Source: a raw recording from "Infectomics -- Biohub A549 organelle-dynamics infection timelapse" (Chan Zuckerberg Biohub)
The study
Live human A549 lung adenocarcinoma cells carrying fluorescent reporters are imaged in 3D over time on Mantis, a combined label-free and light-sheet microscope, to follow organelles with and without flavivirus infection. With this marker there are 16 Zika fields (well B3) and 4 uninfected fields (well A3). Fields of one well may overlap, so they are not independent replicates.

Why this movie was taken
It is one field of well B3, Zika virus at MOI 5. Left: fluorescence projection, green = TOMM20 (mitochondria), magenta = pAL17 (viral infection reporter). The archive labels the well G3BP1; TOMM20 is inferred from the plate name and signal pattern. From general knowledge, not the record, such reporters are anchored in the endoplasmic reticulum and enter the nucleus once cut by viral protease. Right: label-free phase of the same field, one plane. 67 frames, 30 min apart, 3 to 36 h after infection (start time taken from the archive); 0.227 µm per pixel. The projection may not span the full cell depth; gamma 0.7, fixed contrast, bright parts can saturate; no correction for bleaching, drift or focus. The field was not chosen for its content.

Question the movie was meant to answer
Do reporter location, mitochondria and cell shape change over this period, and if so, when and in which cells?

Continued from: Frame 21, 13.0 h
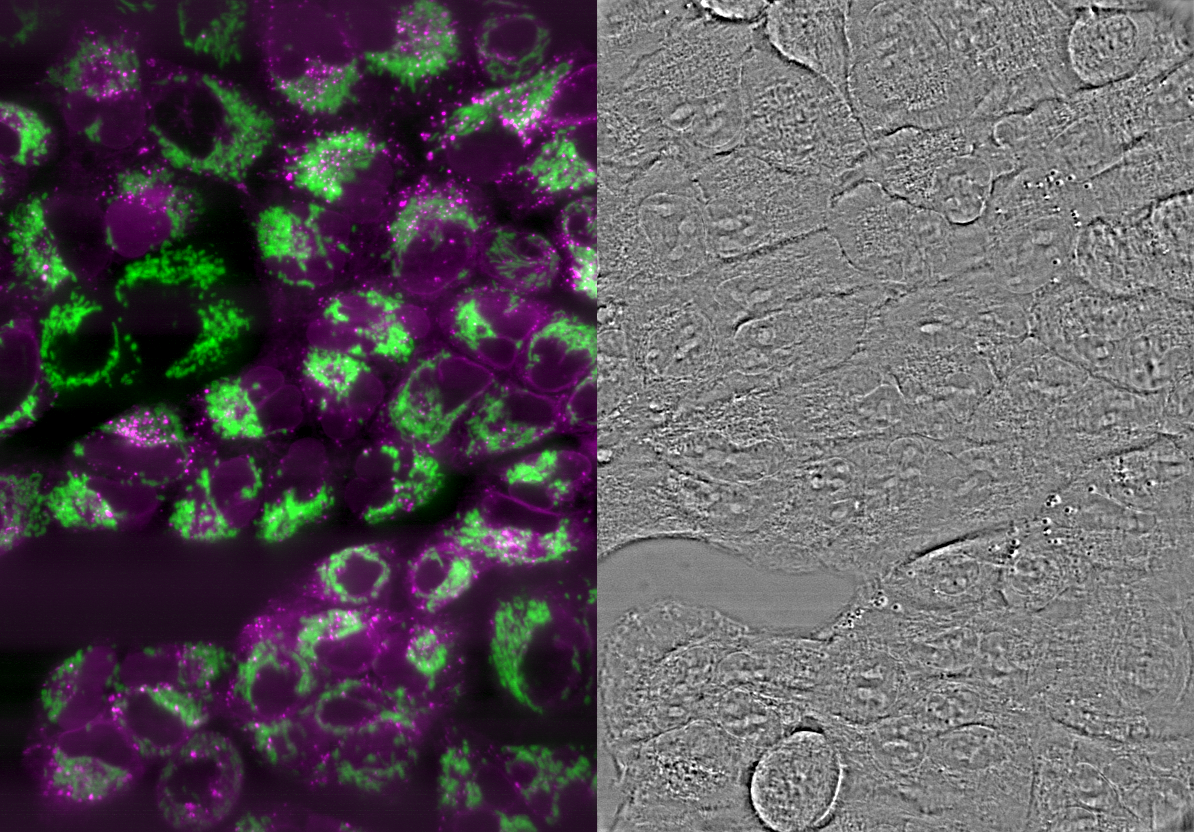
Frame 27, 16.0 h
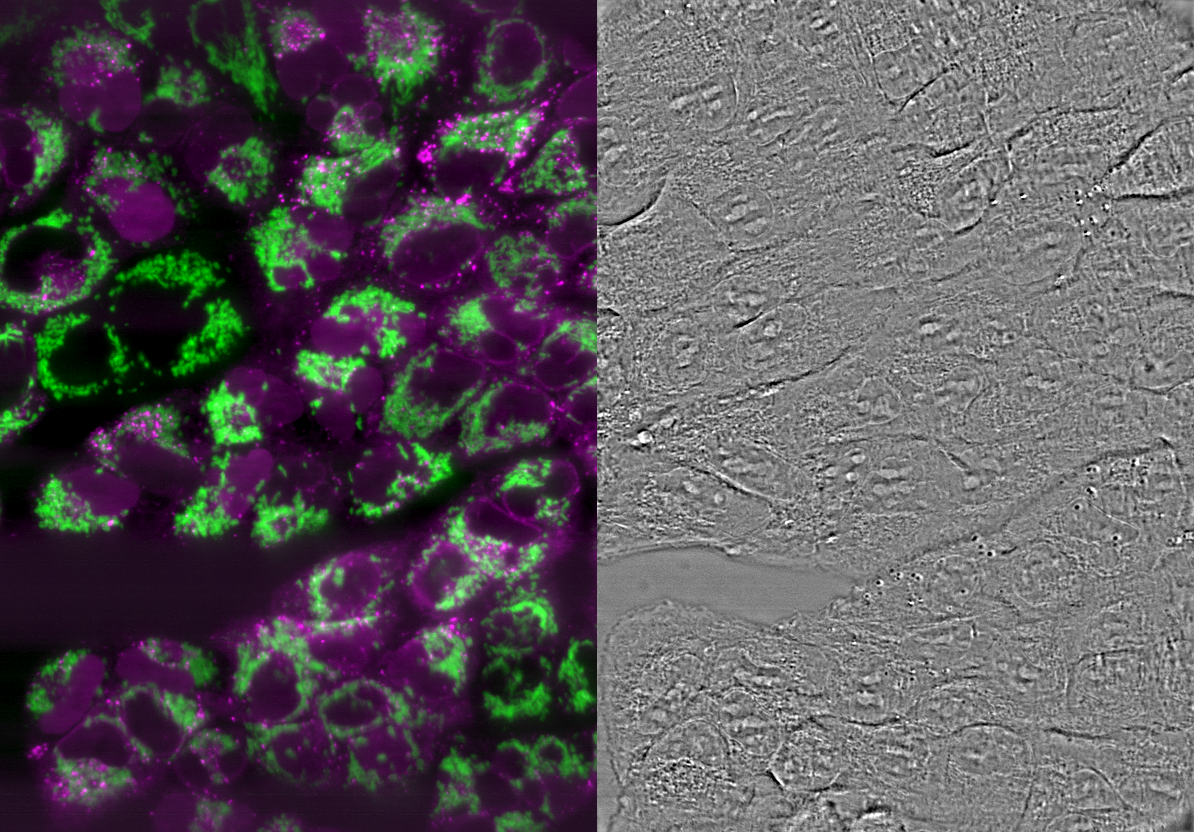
Viral protease activity is probably spreading from one cell to several, although the sheet still divides. The first switched cell keeps an evenly filled, pAL17-bright nucleus to 16 h without rounding, so its signal is sustained. Two more fill from about 14.5 h: an elongated nucleus in the row above the lower gap, whose pAL17 roughly doubles and nearly matches the first, and the flat upper-left cell, which rises more modestly. That upper-left nucleus already forms two rounded lobes with mitochondria between them before it fills, so its shape does not follow from release. Other nuclei above the gap and in the lower-left cluster brighten a little. Staggered, graded onset would fit cells differing in viral dose, replication and reporter level; for the weaker nuclei, leftover mitotic mixing remains possible. Nuclei in the reporter-poor group stay dark, arguing against a general background rise, but those cells cannot exclude infection.

Mitochondria in the switched cells remain a perinuclear network, with no collapse or rounding following release so far.

The lower-edge cell divides by 14.0 h, a reporter-dim upper cell by about the same time, and another upper cell and a lower-right cell by 14.5 h; most daughters soon respread. The left-margin cell now encircles its nucleus with mitochondria and pulls in an edge, perhaps before mitosis.

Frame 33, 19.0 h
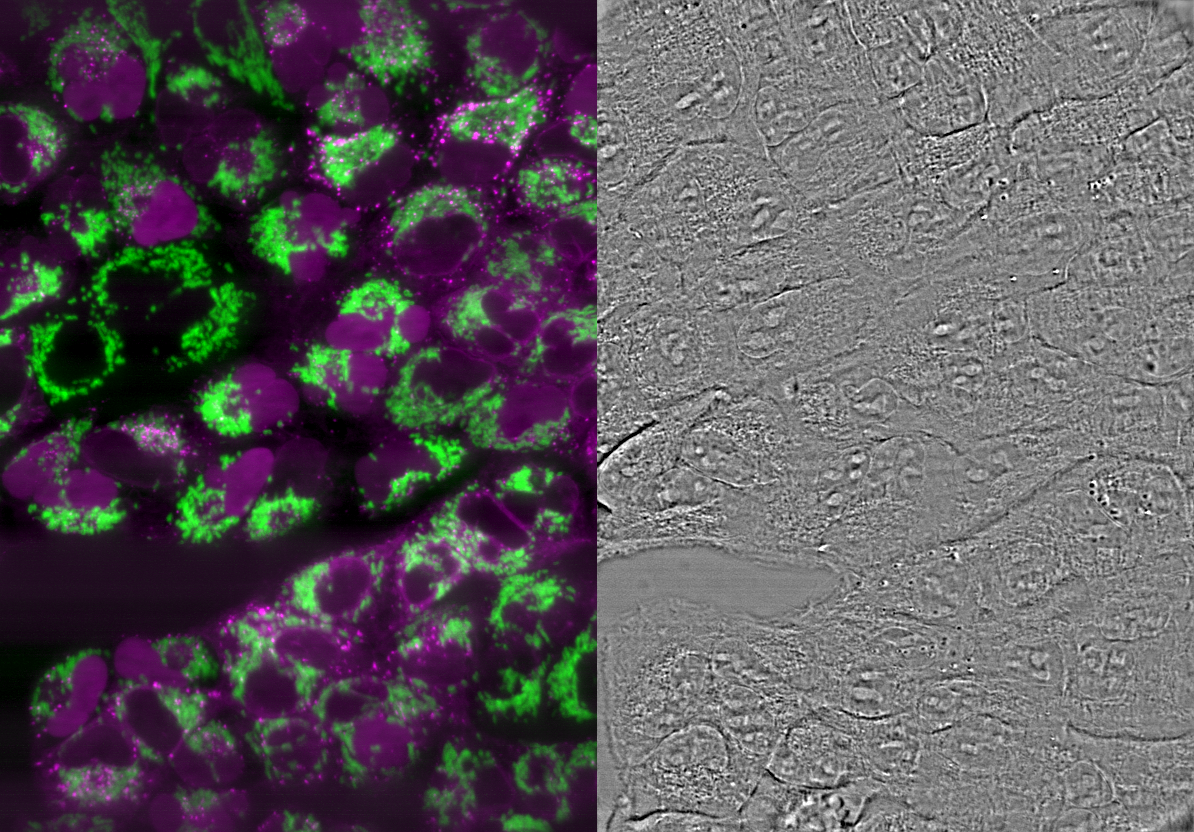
Protease-driven release now probably extends to a cluster of central cells and to one farther off. Beside and above the lower gap, several nuclei that were dim or modest at 16 h fill with even pAL17 by 19 h without rounding, so gradual cleavage and import explain them better than mitotic mixing. A nucleus near the right margin, away from that cluster, doubles its pAL17 over the same three hours, and a lower-cluster nucleus also brightens. The first two switched nuclei stay full, whereas the left-margin cell's daughters and the reporter-poor nuclei remain dim or dark, so release is still cell by cell.

Mitochondria in many switched central cells form compact networks on one side of the nucleus, and some of those nuclei look indented or lobed. In another human cell line, Zika virus gathers the ER into a compact, often ring-shaped compartment beside a nucleus that becomes bean-shaped (PMC8699624), which this could reflect; but unswitched daughters also polarize their mitochondria, so that feature is not specific.

Division continues: the left-margin cell rounds at 16.5 h and is two by 17.0 h, and an upper-right cell rounds at 16.5 h, then respreads, probably after dividing. A lower-edge cell stays round and rough throughout, too long for ordinary mitosis; it may be detaching or dying, but its infection state is unclear.

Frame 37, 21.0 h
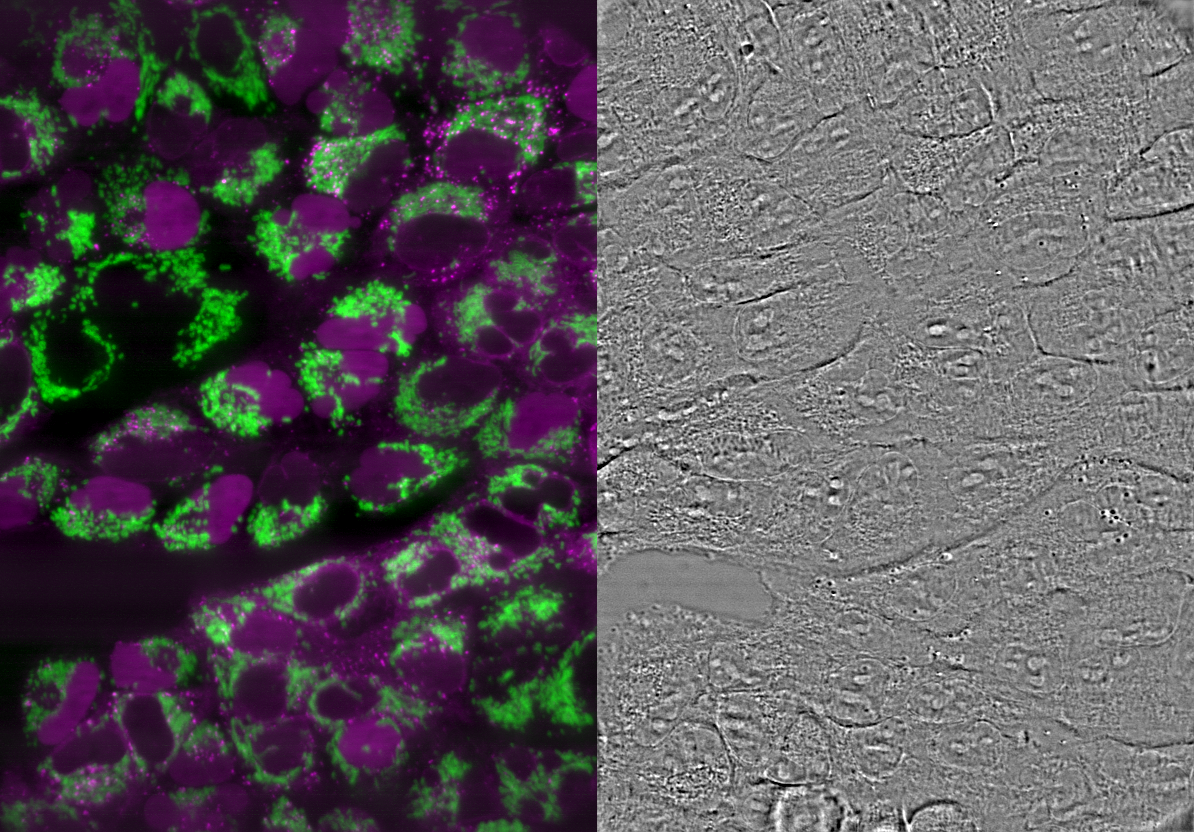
Protease release is now mainly deepening in cells that had already begun to fill. The cell at the end of the row above the lower gap had a dim nucleus at 19 h; pAL17 there rises slightly by 21 h without rounding, so ongoing cleavage and import fit better than mitotic mixing. The right-margin nucleus and a lower-cluster nucleus brighten as well and end brighter than it, so progress is not confined to neighbours of the first cells. Earlier switched nuclei stay full, but the cell between two of them and a punctate neighbour behind remain dim, so adjacent cells still differ in infection stage, or in reporter level.

In several switched cells, mitochondria loop around a TOMM20-poor zone beside an indented nucleus. Remodelled ER with replication sites could exclude them, and in other cells that compartment forms around the centrosome and Golgi (PMC8699624), so the two need not be alternatives; but the dim neighbour has a similar ring, so the zone alone does not prove infection. Mitochondria otherwise remain networked.

The sheet still closes the gap. I see no clear new division. The lower-edge cell stays round and rough, and a second rounded edge appears beside it by 20.5 h, cause unknown.

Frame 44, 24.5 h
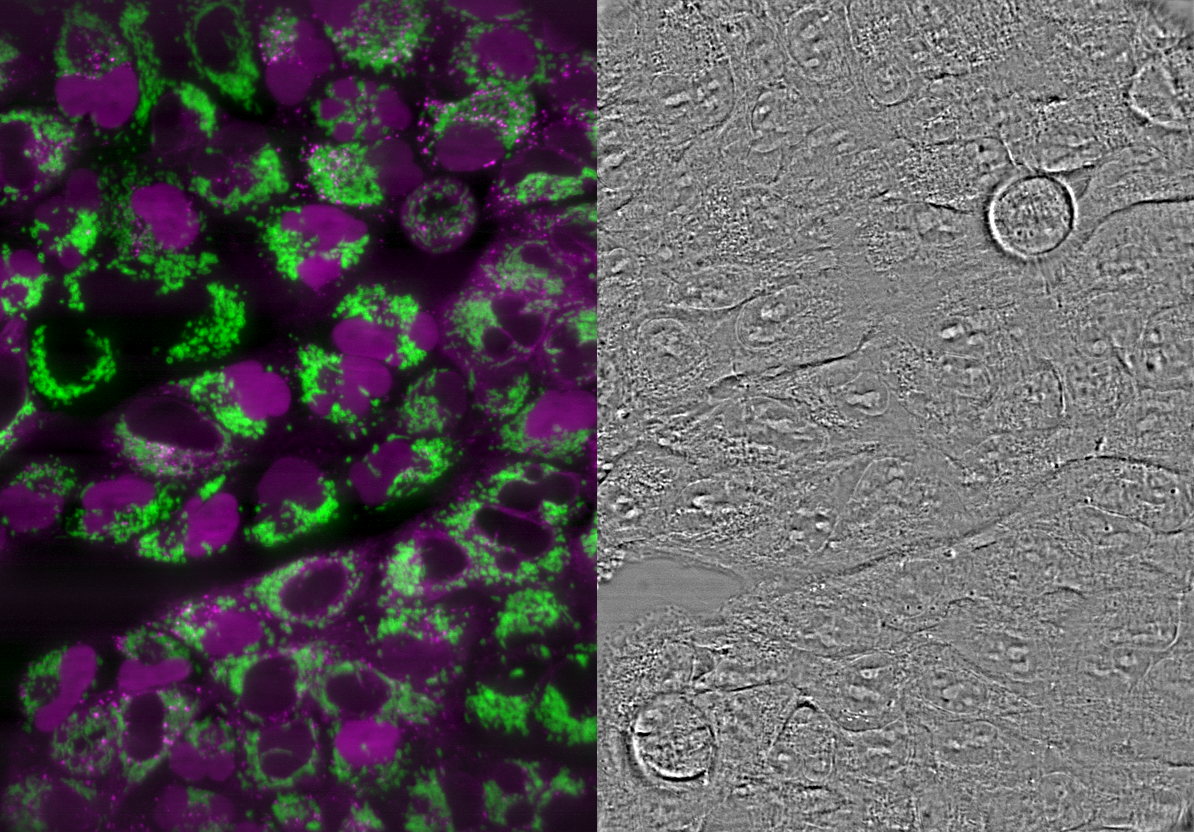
Infected-looking and dividing cells still share the sheet, and pAL17 release is reaching new cells. In the dim cell between two switched neighbours above the lower gap, the nucleus fills modestly and evenly by 24.5 h without rounding. The nucleus near the right margin, already partly filled, keeps rising and becomes one of the brightest; two upper-right nuclei, one in the cell with bright puncta, barely change. The punctate neighbour behind the row shifts its mitochondria across the cell and exposes a dark, rimmed nucleus, so its reporter still looks mostly uncut.

Division is clearest in a cell with a dark nucleus right of the central switched cluster: it is a bridged pair at 23.0 h and flattening by 23.5 h. The large dark-nucleus cell above draws in from 23.0 h and is fully round at about 24 h, its mitochondria ringing a clear centre that fills in by 24.5 h, probably in mitosis. Lower-left and upper-right cells also round up, outcome unknown.

Long-switched cells stay spread, with lobed nuclei and mitochondria packed into the indentations. The lower-edge rounding is gone by 22.0 h, weakening my suspicion of death, though that cell may have left view.

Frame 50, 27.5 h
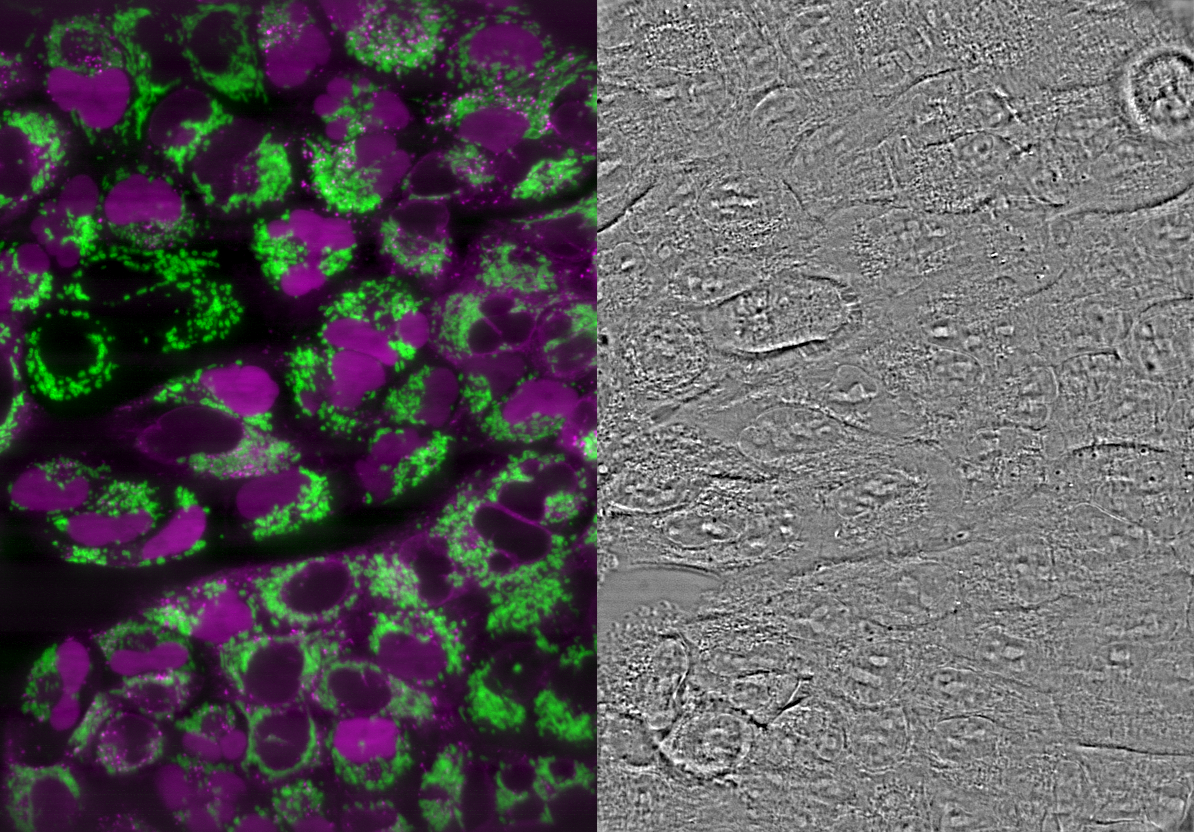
Cells with and without apparent pAL17 release are still sharing the sheet, and division continues. The large dark-nucleus cell does complete the mitosis I suspected: fully round since about 24 h, it becomes a pair by 26.0 h and flattens by 26.5 h. Its daughters' nuclei stay much darker than switched ones, again showing that mitosis need not load reporter. In the lower-left cluster two neighbours go in turn. The cell round since 23.5 h breaks into rough, small bodies at 26.0 h and then partly flattens, so it probably divided. Beside it a cell with a dark oval nucleus draws in at 25.5 h and is round at 26.0 h, ringed by mitochondria; by 27.0 h two mitochondria-lined nuclei lie there, so it probably divided too. The upper-right cell stays round throughout, suggesting mitotic delay or detachment.

The reporter-poor cell spreads its mitochondria from a clump around its nuclear region and pulls in an oval edge by 27.5 h. Earlier cells did this before mitosis, but injury is possible.

Release deepens modestly in an upper central nucleus, while the punctate cell's large nucleus stays dark. Long-switched cells remain spread; mitochondria still fill the clefts of their lobed nuclei without collapsing, so protease activity has not yet led to obvious death.

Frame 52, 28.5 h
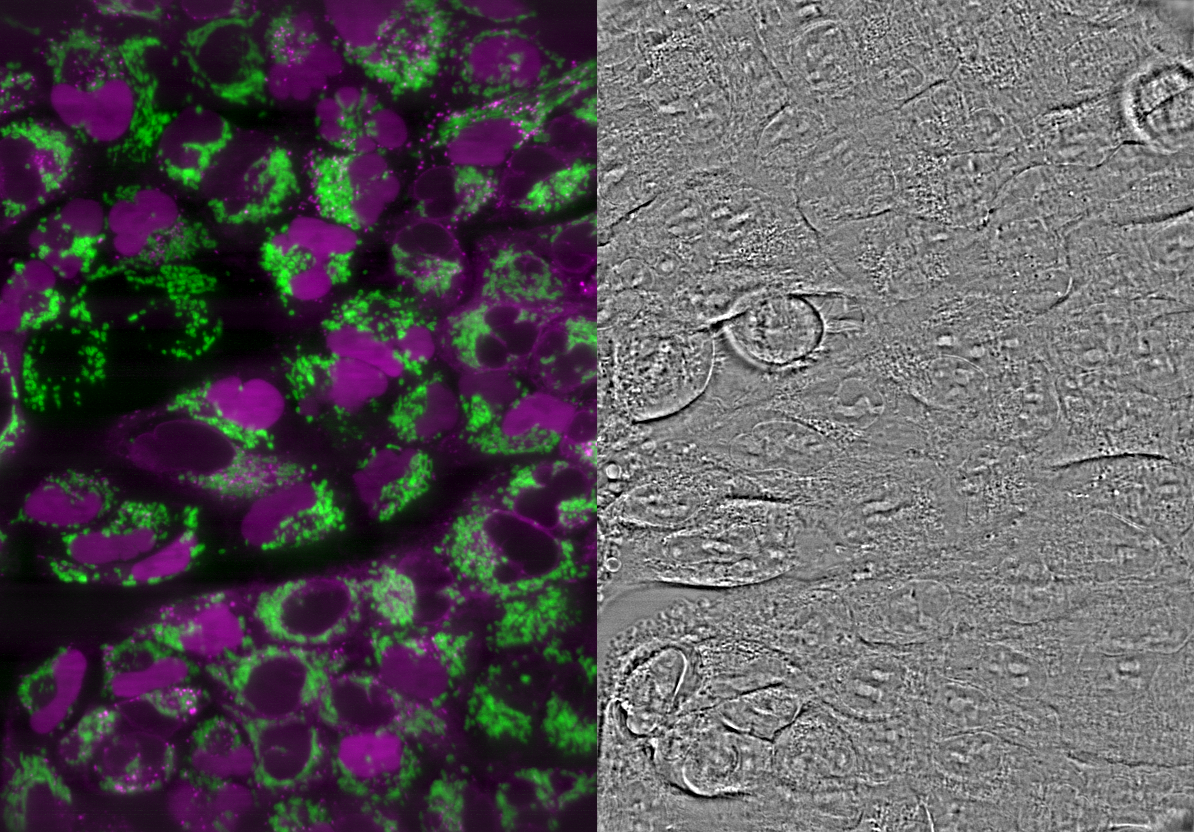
The two reporter-poor cells beside the left margin are now rounding, so the reporter-poor group I have often treated as one stressed cell includes at least two. The one nearer the centre shrinks from an oval to a compact sphere by 28.5 h, leaving retraction fibres attached. Its neighbour draws in a sharp, curved edge while its ring of mitochondria breaks into scattered clusters. The sequence resembles earlier mitoses, with cortical tension rising and adhesion weakening, but neither cell has divided, so injury remains possible. With so little pAL17, their infection state is unknown.

The upper-right round cell has stayed round for at least four hours and now shows a bar across its middle. This could be a metaphase plate or cleavage furrow, suggesting slow mitosis over simple detachment.

Some long-switched cells deform their nuclei further: one central nucleus acquires a distinct notch by 28.0 h and keeps it, while pAL17 stays inside. That suggests mechanical pressure or envelope remodelling, not rupture. The punctate cell's large nucleus stays as dark as before, so this cell still shows no release.

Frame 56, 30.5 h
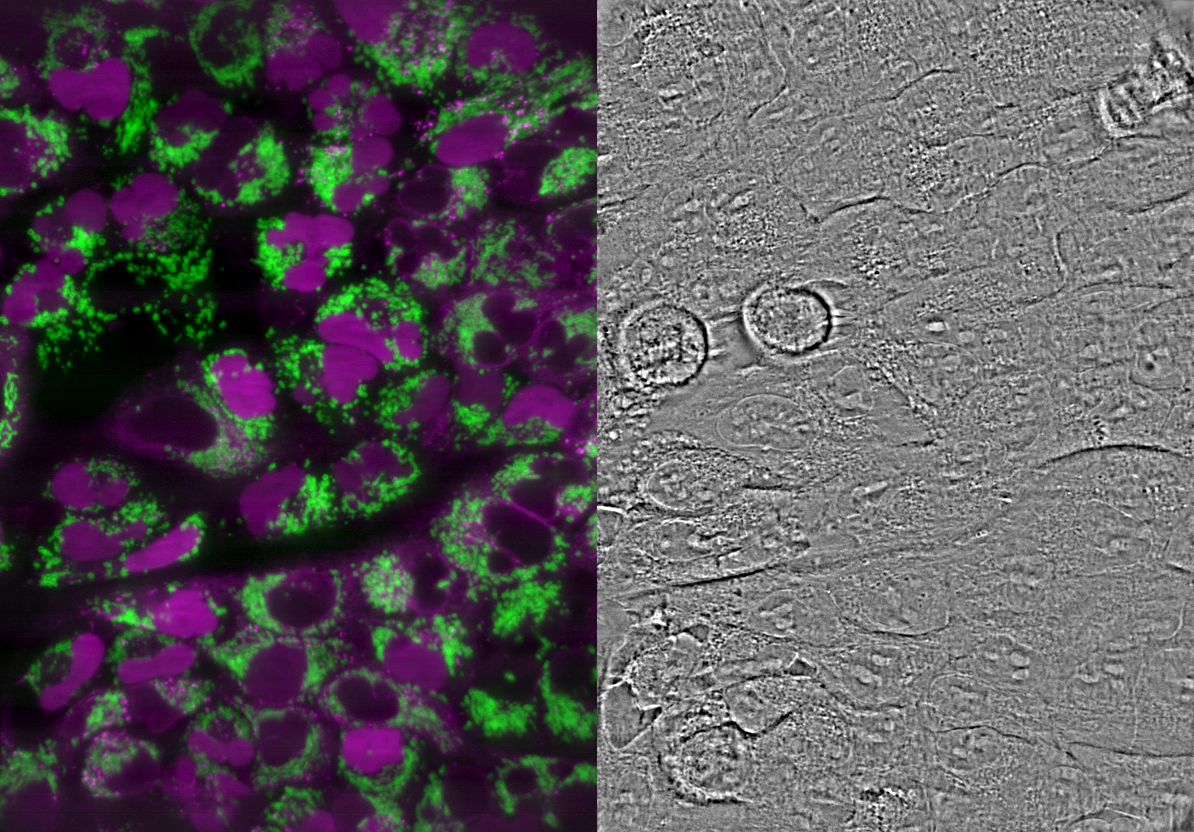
Rounding is now sustained in the two reporter-poor cells. The one nearer the centre stays a sphere from 28.5 to 30.5 h without dividing, while its left-margin neighbour finishes contracting by about 30.0 h, still tethered by retraction fibres. Slow or blocked mitosis is plausible, but their scattered TOMM20 fragments do not settle it, partly because rounded cells may rise out of the projected depth.

The upper-right round cell turns angular at 29.0 h, then blebs and stays rough to 30.5 h. Earlier cytokinetic blebs vanished within half an hour, so failed mitosis or death now looks likelier than the slow division I favoured.

Switched cells stay spread. In two central ones the nuclear lobes separate further around mitochondria-filled clefts while retaining pAL17, suggesting continued pressure or envelope remodelling rather than rupture. The cell at the end of the row spreads its mitochondria from one side to encircle its nucleus, perhaps before mitosis. The punctate cell's nucleus remains dark, so release still varies between neighbours.

